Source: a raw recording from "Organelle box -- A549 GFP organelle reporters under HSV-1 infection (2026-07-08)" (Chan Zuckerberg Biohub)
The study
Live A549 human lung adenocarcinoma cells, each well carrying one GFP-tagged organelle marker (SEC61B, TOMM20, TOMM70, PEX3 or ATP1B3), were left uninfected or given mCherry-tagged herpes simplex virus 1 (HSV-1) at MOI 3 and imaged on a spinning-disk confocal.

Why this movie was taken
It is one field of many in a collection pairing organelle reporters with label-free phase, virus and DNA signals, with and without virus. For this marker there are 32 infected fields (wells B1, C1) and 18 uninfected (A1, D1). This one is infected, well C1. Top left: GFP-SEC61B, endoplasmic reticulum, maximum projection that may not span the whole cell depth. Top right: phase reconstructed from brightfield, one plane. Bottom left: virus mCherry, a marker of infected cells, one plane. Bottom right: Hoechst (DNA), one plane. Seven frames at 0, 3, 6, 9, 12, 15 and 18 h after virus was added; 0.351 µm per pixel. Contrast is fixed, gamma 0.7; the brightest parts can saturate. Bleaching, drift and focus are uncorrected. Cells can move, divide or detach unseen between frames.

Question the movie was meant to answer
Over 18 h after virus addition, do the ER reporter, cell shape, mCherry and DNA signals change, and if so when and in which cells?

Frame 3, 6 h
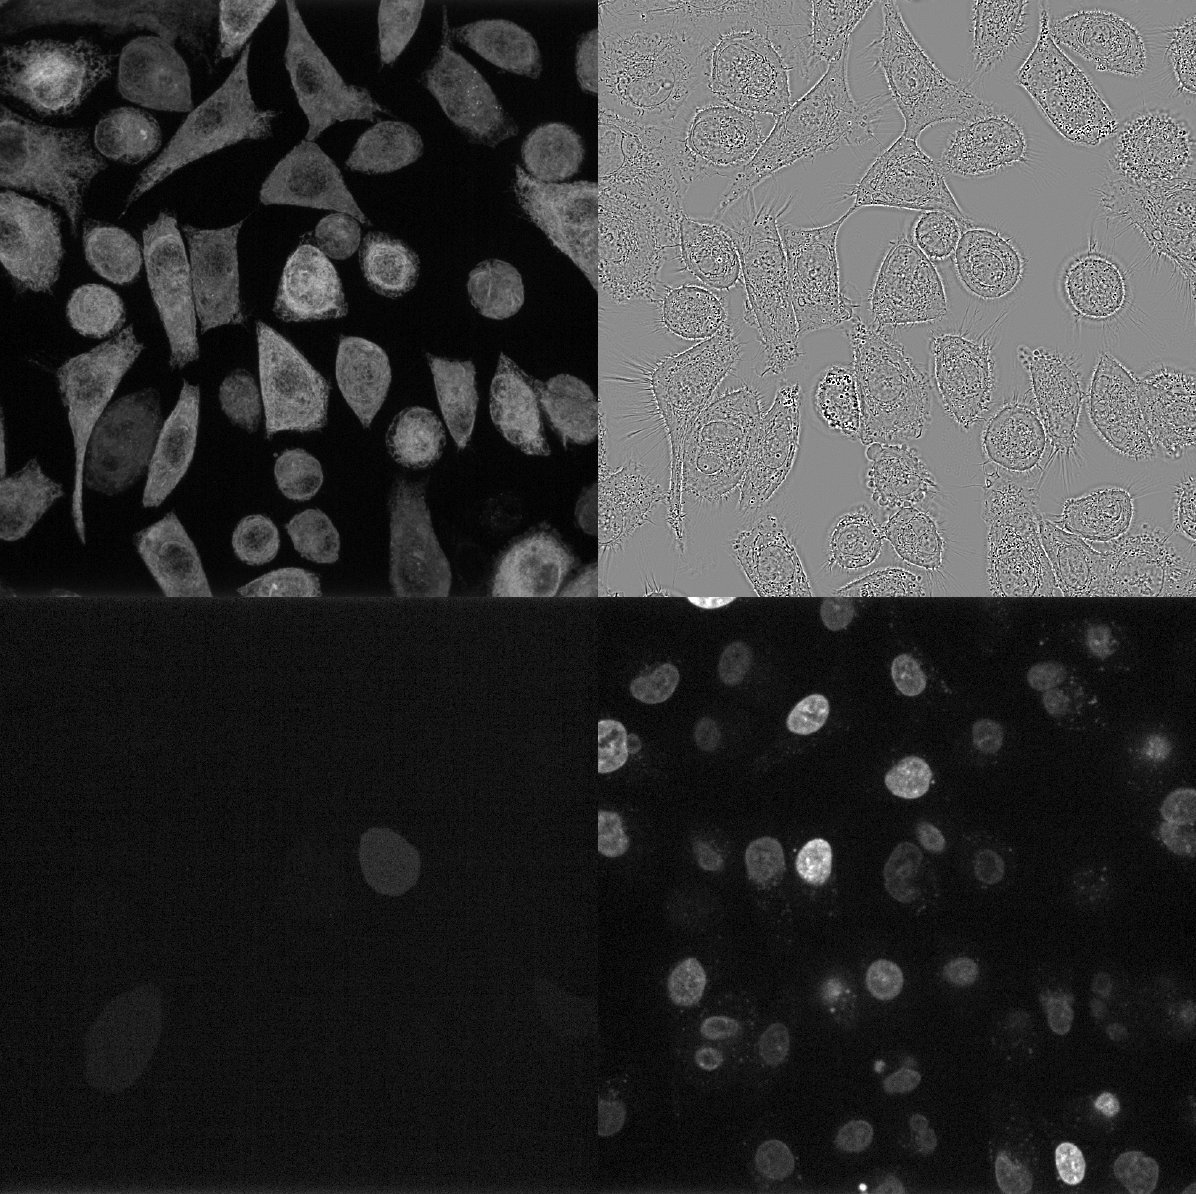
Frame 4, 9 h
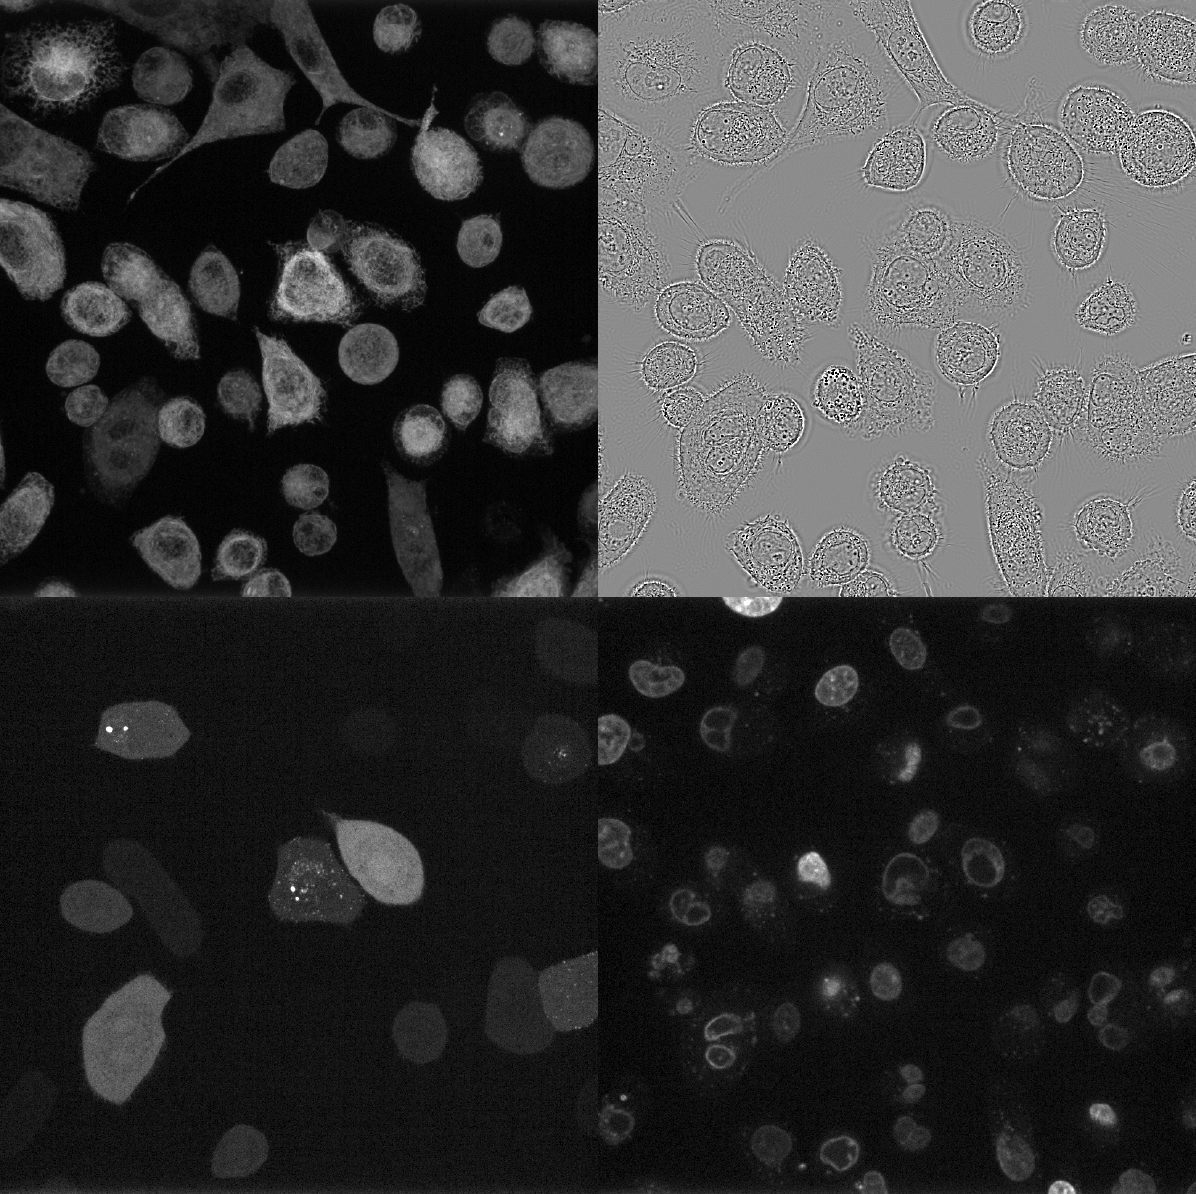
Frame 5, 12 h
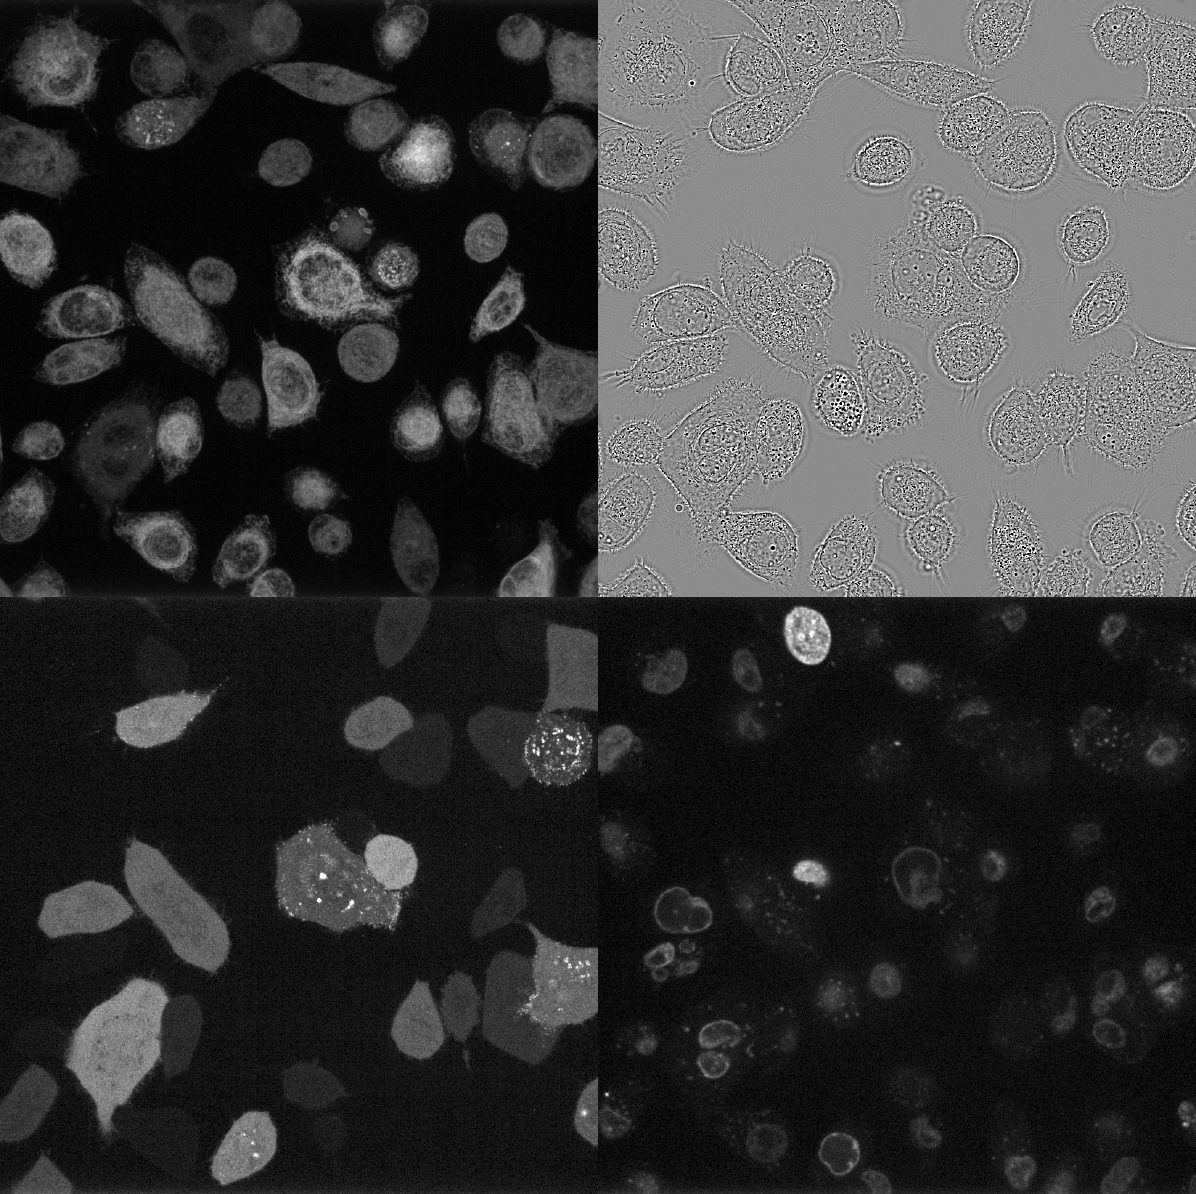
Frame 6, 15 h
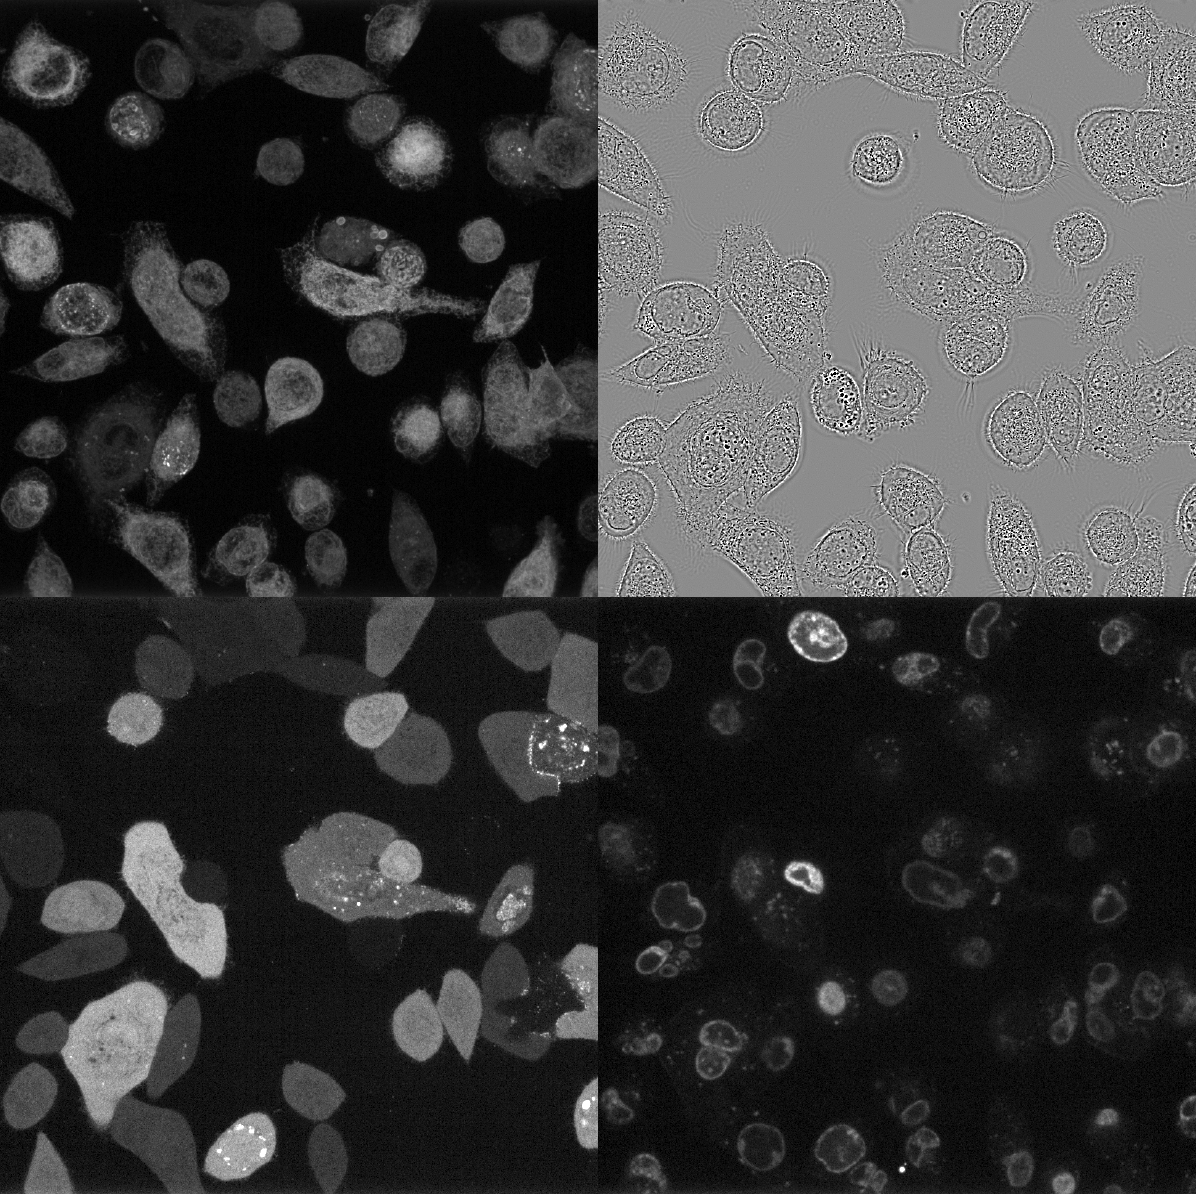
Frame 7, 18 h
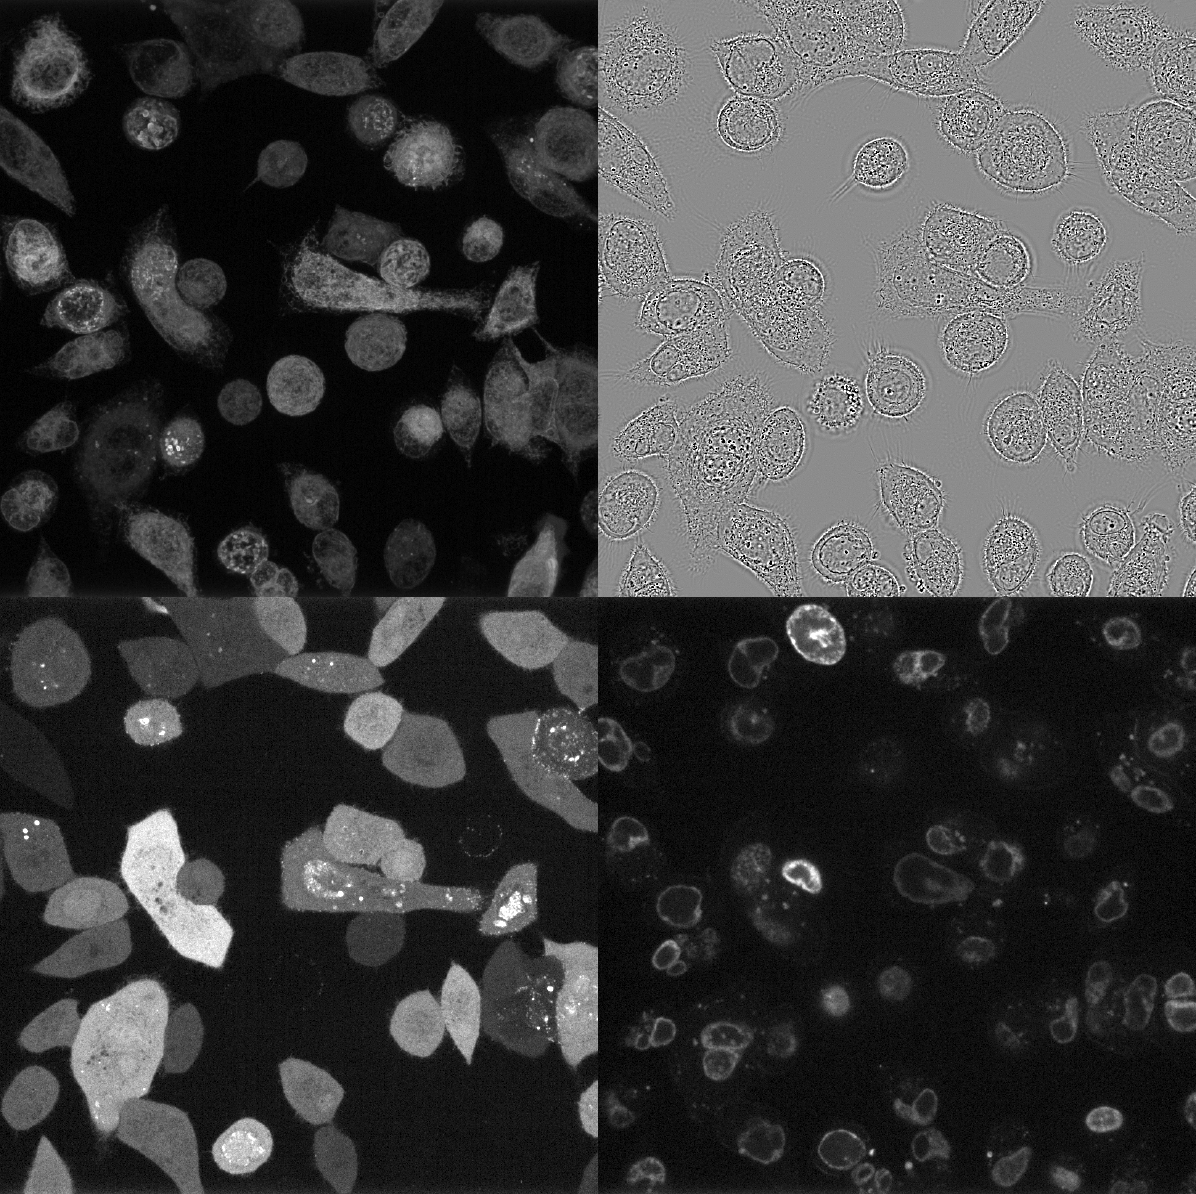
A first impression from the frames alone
Virus-tagged puncta build a near-complete ring around a cell that makes no detectable mCherry. Frames: a sparse arc of dots at 15 h becomes a nearly closed ring at 18 h while the cell interior stays at background. Inference: particles or debris released by the punctate neighbours stick to this cell's surface and accumulate, or particles are trapped at the rim of a cell whose own expression is blocked. Established knowledge: HSV-1 virions bind surface heparan sulfate, and the surface of an already infected cell can resist productive superinfection. The cell could therefore be a recipient of progeny that does not express. A ring in one plane is the expected section through a shell of particles on a sphere.

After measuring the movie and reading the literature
Virus-coloured specks gather around a few non-glowing cells
Late in a herpes infection, faint red specks collect around the outline of 3 of 12 measurable cells that show little or no red viral colour inside, and of none of 48 uninfected cells; the specks may be material shed by neighbours, but their source was not seen.

Late in this infection a few cells without clear reporter expression acquire a dotted outline. At 18 h, at least 4 rim dots were found in 3 of 12 measurable mCherry-negative cells over four infected fields and in 0 of 48 uninfected cells; at 15 h in 3 of 23 and 0 of 57. All cases are in well C1; the B1 fields gave 0 of 4 at 18 h and 0 of 12 at 15 h. Most negative cells have no ring.

The reader's cell is real: 0, 2, 6 and 17 dots at 9, 12, 15 and 18 h, 15 of the last 17 within 1.8 µm of the GFP outline, p 0.0003. The 12 h pair is within what uninfected cells can score. The interior is raised at 18 h (36 against 28 units), so 'stays at background' is only partly right. A second ring in the same field has 10 rim dots and a dark interior.

What could not be tested comes first for the cause. No dot was seen leaving a donor, mCherry is one plane, and the tag is unnamed. The best account, at about 65%, is material shed by infected neighbours attaching to cell surfaces. Timing, absence from two uninfected fields and the dark interiors of two decorated cells support it. Against it are the absence in B1, no donor-facing bias, and in C1_15 the overlap of many dots with a bright neighbour's border. The chief rival, export by the cell itself, has a visible model: a dim C1_15 cell with internal puncta and later rim dots.

A blocked or superinfection-resistant recipient is not supported. Infection state is unknown, Hoechst does not decide it, and one rim-dotted cell at 15 h, already faintly positive, is clearly positive at 18 h. The ring cell cannot be followed securely before 9 h, because one round cell at 6 h gives way to two cells at 9 h; my earlier claim that it was round at 6 h is withdrawn.

Projection did not make the ring, since mCherry is a single plane, but the GFP outline is projected and the 3 h interval hides movement. The nearest paper opened, PMC10883806, shows tagged HSV-1 particles passing to an uninfected Vero cell that later becomes infected. What is left as new is small: a sparse, nearly all-round arrangement on three reporter-negative A549 cells. A depth stack in mCherry, an identified tag and minute-scale imaging would decide the source.

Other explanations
1. The cell makes and exports its own particles at low diffuse mCherry (about 20%). For: a dim infected C1_15 cell has bright internal puncta at 9 h and rim dots later; the ring cell's interior rises. Against: one interior dot of 17 in the ring cell, 0 of 10 in the second; but only one plane was seen.
2. Blocked or superinfection-resistant recipient (about 7%; this would be a reason for trapping, not an alternative source). Infection state is untested; Hoechst rim/centre (1.15-1.44) is within or near the uninfected 18 h range (0.72-1.37). Against: the second ring cell was spread until 12 h and the C1_15 cell stayed flat; one of the three cells with at least 4 rim dots at 15 h (x 375, y 345, already 7 grey above background) is clearly mCherry-positive at 18 h, so dots do not imply a block.
3. Dots just inside the membrane, on the glass at the cell edge, or on a neighbour's processes (about 6%). One plane cannot exclude these; the closed ring makes processes unlikely for the main cell.
4. Noise, bleed-through or medium debris (about 2%). Cell-free dots per 1000 px against negative rims at 18 h: C1_10 0.009 v 1.72, C1_15 0.080 v 1.42, but B1_10 0.031 v 0.

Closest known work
Nearest: PMC10883806 (passages opened). Live HSV-1 with tagged capsids in Vero cells; particles gather at the periphery, and a cluster passes at about 14 h to an uninfected cell that later expresses capsid protein. Same: tagged particles on a not-yet-expressing cell. Different: bolus at a contact, identified capsid tag. Left as new: a sparse, nearly all-round arrangement on 3 reporter-negative A549 cells, with no known tag.
PMC9241892 (passages opened): capsids of a second inoculum at the periphery of already infected cells; for HSV-1, peripheral capsids rise without reduced internalisation. Different: known infected cells, added virus.
PMC8704881 (review, passages opened): heparan sulfate can hold progeny on cells, heparanase releases it. Different: on producers.
PMC6570482 (passages opened): ICP4-negative, abortively infected cells and probable secondary infections at 8 and 11 h. Different: no surface particles in the passages read.
PMC8150390, PMC4810564: abstract openings only.

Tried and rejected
Ring cell followed back before 9 h: not secure. One round cell at 6 h (x 497, y 288) is replaced at 9 h by two smaller cells, the ring cell and the lower cell; division, or arrival of a second cell, fits. I withdraw the earlier statement that the ring cell was round by 6 h.
'5 of 7 negative objects have no rim dots': this depended on the stricter threshold; at 12 grey one of them has 2. Replaced by the count in a check.
Donor-facing bias: not found (p about 0.5, 0.5; 0.13 for the second ring), weak test with 6-17 dots.
Misregistration: the best shifts are 2-4 px and reduce the distance to the outline slightly.
Projection or excerpting: mCherry is a single plane, so projection did not make the ring. The GFP outline is a maximum projection, so dots can be misplaced relative to the true edge. 3 h sampling hides transfer; resizing, gamma and 8-bit video can hide faint dots.
Hoechst as an infection test: not decisive. A second C1_15 area showed no clear ring. Weakly expressing cells were not counted because bright edges bias the detector.

